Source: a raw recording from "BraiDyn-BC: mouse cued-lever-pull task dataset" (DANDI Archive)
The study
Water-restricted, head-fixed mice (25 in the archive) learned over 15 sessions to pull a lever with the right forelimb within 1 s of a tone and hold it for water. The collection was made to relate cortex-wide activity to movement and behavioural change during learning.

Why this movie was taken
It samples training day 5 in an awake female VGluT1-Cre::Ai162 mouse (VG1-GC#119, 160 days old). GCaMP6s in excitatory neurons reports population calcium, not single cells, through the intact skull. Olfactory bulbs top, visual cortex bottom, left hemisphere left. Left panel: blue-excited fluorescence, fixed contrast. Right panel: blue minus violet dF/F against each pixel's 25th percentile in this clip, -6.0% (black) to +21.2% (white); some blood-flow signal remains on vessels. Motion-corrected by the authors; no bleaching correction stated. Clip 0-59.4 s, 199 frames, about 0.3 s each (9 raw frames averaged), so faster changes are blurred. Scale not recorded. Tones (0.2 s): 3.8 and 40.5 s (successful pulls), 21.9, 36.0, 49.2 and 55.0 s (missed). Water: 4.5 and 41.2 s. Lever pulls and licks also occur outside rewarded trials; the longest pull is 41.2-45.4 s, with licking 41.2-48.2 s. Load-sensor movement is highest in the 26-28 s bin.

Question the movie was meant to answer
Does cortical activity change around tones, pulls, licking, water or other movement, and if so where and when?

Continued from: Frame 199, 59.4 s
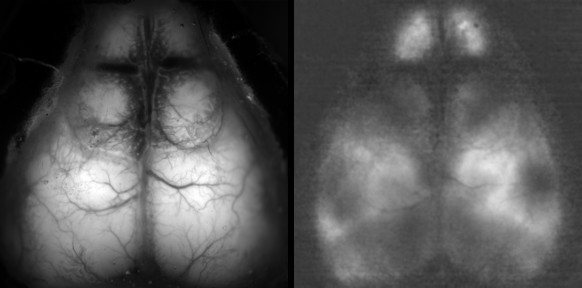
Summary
Excitatory neurons across the dorsal cortex moved repeatedly between quiet, more posterior-dominated states and bilateral sensorimotor bursts. Limb and frontal-lateral motor areas were recruited together for seconds, with the stronger side changing, so the bursts probably combined the pull, licking, posture and sensory feedback. GCaMP6s decay smoothed their endings.

A burst was fading as the clip began. Each of the eight later bursts started within about one 0.3 s frame of a lever pull with licking: the two rewarded pulls (4.5 and 41.2 s), three without a tone in the preceding 3 s (11.3, 17.5 and 31.5 s), and three late pulls 1.8-2.7 s after missed tones (24.6, 51.3 and 56.8 s). The second rewarded pull brought the longest episode, about 8 s. The strongest face and lateral motor activity (33.0 s) and the late right-sided surge (58.5 s) fit the lever and lick records poorly, so other movement probably contributes.

Between bursts, lateral cortex often fell below baseline, sometimes just before a pull (4.2, 10.5-11.1, 56.7 s). Visual cortex, and sometimes retrosplenial cortex, became active in quiet periods. The olfactory bulbs commonly surged after the cortex.

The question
Yes for pulls with licking, no for tones alone. Limb, frontal-lateral motor and face areas jump at pull-and-lick onset, rewarded or not, by about 9% on average, far more than at shuffled times. Missed tones bring no broad burst until a late pull follows, and the 36.0 s tone is followed by none before the next trial. The response is bilateral rather than simple left-sided forelimb control. Activity is also high in the 26-28 s movement peak, during a run of pulls. Pull, lick, water and arousal start together, so 0.3 s averages cannot separate them. Two rewarded trials and residual blood or motion signal prevent causal claims or conclusions about reward or learning.

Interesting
1. The bulbs are below baseline when cortex is recruited at 11.4, 17.7, 24.6, 31.5 and 41.1 s, and peak later; across the clip they follow sensorimotor cortex by about 0.6-0.9 s. Two other sessions of this mouse and one of another show a lag near 0.6 s, so it is fairly secure; its cause is not. A small early rise often starts with the cortex. Sniffing could follow arousal or movement. Recording respiration with faster imaging, and blocking nasal airflow, would test it.

2. Retrosplenial cortex rises less than 1 s before pulls at 4.5, 11.3, 24.6 and 56.8 s, and faintly before 41.2 s. It could mark a quiet or preparatory state. Confidence is low: there is no lead at 17.5, 31.5 or 51.3 s, it also rises without a pull (15.9 s), and other sessions show no consistent lead. Many onsets aligned to pupil, face and body video, then retrosplenial silencing, would test whether it predicts or helps trigger them.

3. A right visual focus recurs without an equal left partner, mostly in quiet periods (2.1, 20.4-21.6, 51.0 s). The asymmetry is clear in these moments but not a fixed bias: the left leads at other times, and two other sessions of this mouse show no consistent right bias. One-sided visual input or spontaneous visual activity could explain it. Eye tracking, darkness, covering either eye and retinotopic mapping would distinguish these.

